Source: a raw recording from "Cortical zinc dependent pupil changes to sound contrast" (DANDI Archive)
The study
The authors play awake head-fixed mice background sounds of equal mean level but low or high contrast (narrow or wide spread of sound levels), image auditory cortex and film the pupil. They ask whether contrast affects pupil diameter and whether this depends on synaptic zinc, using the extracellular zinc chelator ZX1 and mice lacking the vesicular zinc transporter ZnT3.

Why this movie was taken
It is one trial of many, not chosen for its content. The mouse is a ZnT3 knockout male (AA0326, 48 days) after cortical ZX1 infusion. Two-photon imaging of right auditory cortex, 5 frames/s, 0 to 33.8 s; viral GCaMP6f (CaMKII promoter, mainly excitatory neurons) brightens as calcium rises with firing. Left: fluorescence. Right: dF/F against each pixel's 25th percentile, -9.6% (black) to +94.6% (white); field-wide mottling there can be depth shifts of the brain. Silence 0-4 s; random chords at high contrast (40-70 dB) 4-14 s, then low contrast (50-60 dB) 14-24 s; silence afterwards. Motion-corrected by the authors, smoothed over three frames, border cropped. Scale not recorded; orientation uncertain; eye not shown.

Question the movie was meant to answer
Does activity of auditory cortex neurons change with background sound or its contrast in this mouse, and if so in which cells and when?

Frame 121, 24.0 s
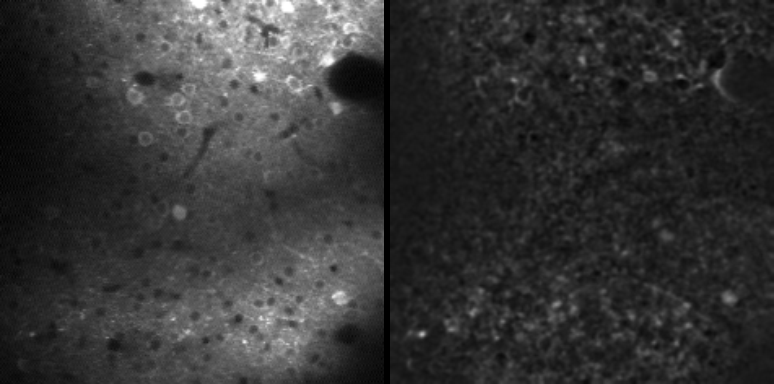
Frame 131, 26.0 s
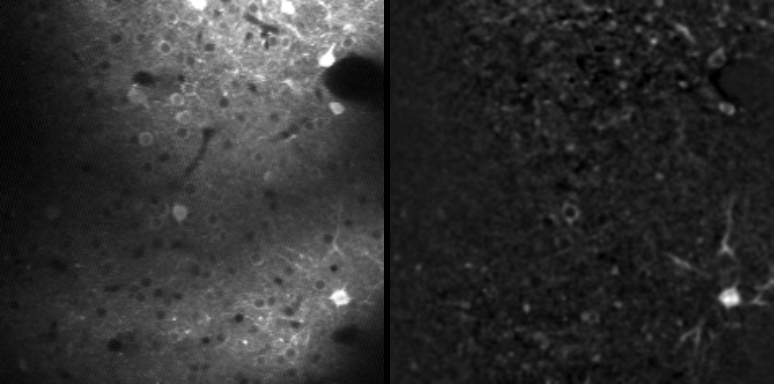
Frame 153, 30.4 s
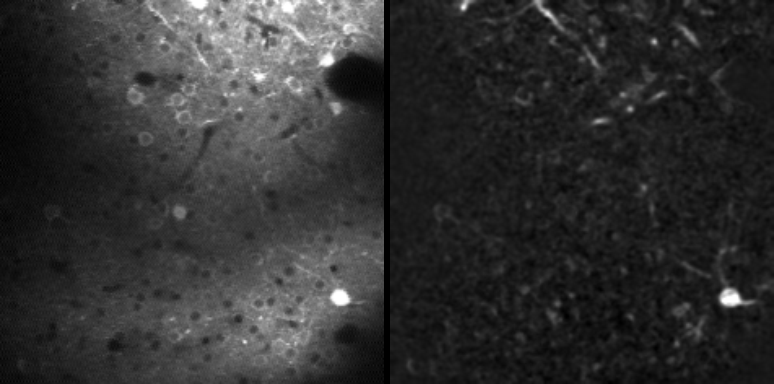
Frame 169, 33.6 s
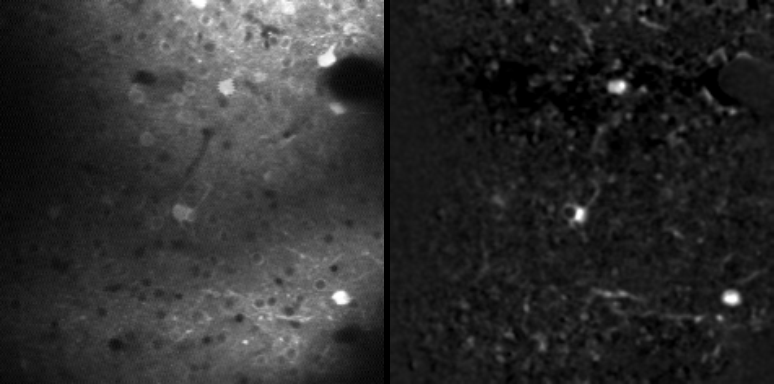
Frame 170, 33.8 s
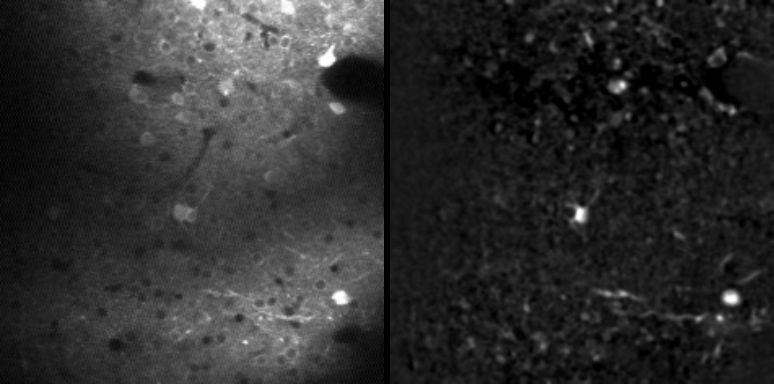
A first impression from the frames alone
Distant neurites and one neuron's dendrites flash together twice, about 4 s apart, and go dark in between. Seen: the dendrites around the soma near the smaller vessel and a set of neurites across the field (two short bars with a spot between them, a straight segment and a top-edge fibre) are bright near 27.0 s, mostly dark at 28.0 and 29.8 s, and bright again at 30.4 to 30.8 s. The remote bars and spot reappear in the same arrangement although the slice differs between 27.0 and 30.4 s. Inference: this is a recurring calcium event shared by separate arbors, or by pieces of one large arbor. Possible causes are common input, a back-propagating burst or dendritic plateau in linked cells, or deep neurons' apical dendrites crossing the slice. A top-edge fibre is still bright at 28.8 s when the others are dark, so the synchrony is not complete. A zinc-related change in dendritic excitability can only be guessed at.

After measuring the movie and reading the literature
Distant neurites flash twice, first after a delay
In silence after the sound, in one trial of one mouse, a neuron's dendrites and several distant neurite pieces lit up twice about 4 seconds apart; the distant set rose about half a second after the neuron the first time and almost together with it the second time, which suggests separate cells but does not prove it.

Not testable here: who owns the neurites, whether they repeat in other trials of this field, and what caused the episode.

After the sound stopped, a neuron beside the smaller vessel lit its dendrites, and neurites far across the field lit up as well. About 4 s later most did so again: 4 of 4 remote pieces and 3 of 4 dendrites. The first reader saw this correctly. It is not the brain moving in depth: frames matched for depth by three methods show the remote pieces at 13% or less, against 34-47% at the flashes. The dendrites go dark between flashes; the soma, which is partly saturated, does not.

'Together' holds for one of the two events. In the first, the remote pieces rise 2.39 frames after the neuron's dendrites (95% 2.11-2.68; about 0.5 s); in the second they lead by 0.3 frames, less than the frame time. Cross-correlation gives a shorter first lag, 1.7 frames, and some remote pieces carry a weak early signal, so the lag concerns the main rise. Time smoothing and raster order are too small to produce it. The remote pieces are as bright the second time, whereas the dendrites fall to about a third or half, though depth may affect that figure.

This favours different cells over one, without excluding late recruitment of one cell's distant branches. The remote pieces share one time course (r=0.94-0.98), and three lie nearly in line, so one arbor cut by the imaging plane is the simplest reading. Ownership is inferred.

Coordination between the sets is suggested only. Three pairs beat all 41 time shifts after the sound, but each has two events, chosen afterwards. The top-edge fibre fails the same test: it flashes alone at frame 146, so it is not counted.

Two of five other movies show repeated joint flashing of separated points, one with the chelator and one without it; two were too quiet and one wild-type movie showed sustained activity instead. The lag was not shown there. Zinc cannot be judged from one trial per mouse.

Arbor-wide dendritic events and the same ownership ambiguity are described in PMC7001879, correlated branches in PMC6974354, and spontaneous coactivity in auditory cortex in PMC6737089. The source paper could not be opened. What remains new is one lag, in one trial: an ordinary finding with one correction to its timing.

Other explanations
(1) A and B are one neuron, distal branches recruited late: about 15%. For: near-equal fall time; an all-or-none distal spike could give equal amplitude twice; the soma is clipped. Against: lag in 1 of 2 events; B at full strength when the neuron's own dendrites are at a third to a half; B lies far from the soma.
(2) Depth shift bringing static fibres into focus: below 3% as the cause of the flashes. Matched frames show 13% at most against 34-47%. Match quality depends on the metric, and one metric found only distant matches for frame 135. A depth share in the smaller second dendrite amplitude, or in the early 13-15% signal of the bars, is not excluded.
(3) Separate cells, chance timing: about 20%, compatible with the best reading except for coordination. Two events per set cannot settle it.
(4) Sound-offset response: about 5%; latency 1.9 s, then about 6.3 s. rec_16124283 does flash at its sound offset.
(5) Zinc-related excitability: untested; one trial per mouse, and a similar repeat occurs without ZX1.
(6) Display saturation: excluded for bars and spot, not for the soma.

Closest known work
Nearest: PMC7001879, passages read: GCaMP6f in layer 5 apical dendrites of barrel cortex, grouped by shared time course; events of arbor-wide extent; authors say two putative trees may be one neuron, or some may be two highly synchronised neurons. Same: kind of event and the ownership ambiguity. Different: area, task, labelling.
PMC6974354, passages read: awake mouse visual cortex layer 5; sibling tuft branches of one neuron correlate (mean r=0.92); about 40% of somatic events weaken towards the tuft. Same: separated pieces with one time course. Different: known ownership.
PMC8376248, passages read: recurring coactive layer 2/3 somata, tested by circular shifts. Different: somata, visual cortex, many events.
PMC6737089, passages read: spontaneous avalanches in mouse auditory cortex; no dendrites.
PMC13326863, passages read: spontaneous twitches modulate some auditory cortex neurons; a possible, unmeasured cause.
Left as new: only the lag in one event and not the next, in one trial.

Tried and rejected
Depth artefact as the cause of the flashes: rejected, three match metrics. Strict synchrony in the first event: rejected at three thresholds with noise resampling. Top-edge fibre as a member of the group: not supported by shifts, so my earlier 'four signals' claim is withdrawn. Exact second-event dendrite amplitude: unreliable; depth-regressed points give 29 then 6%, local-background traces 30-40 then 12-16%. Regressed points also put A's upper and left dendrites slightly later than B in the second event. Event counts include depth artefacts and only located candidates. Excerpting and processing: whole trial, no projection; the 1-2-1 time smoothing is symmetric and widens rises by about a frame but cannot create a 2.4-frame lag; raster order within a 0.2 s frame cannot either. Raw unsmoothed traces were not available. The 25th-percentile baseline sets the zero, not the timing.

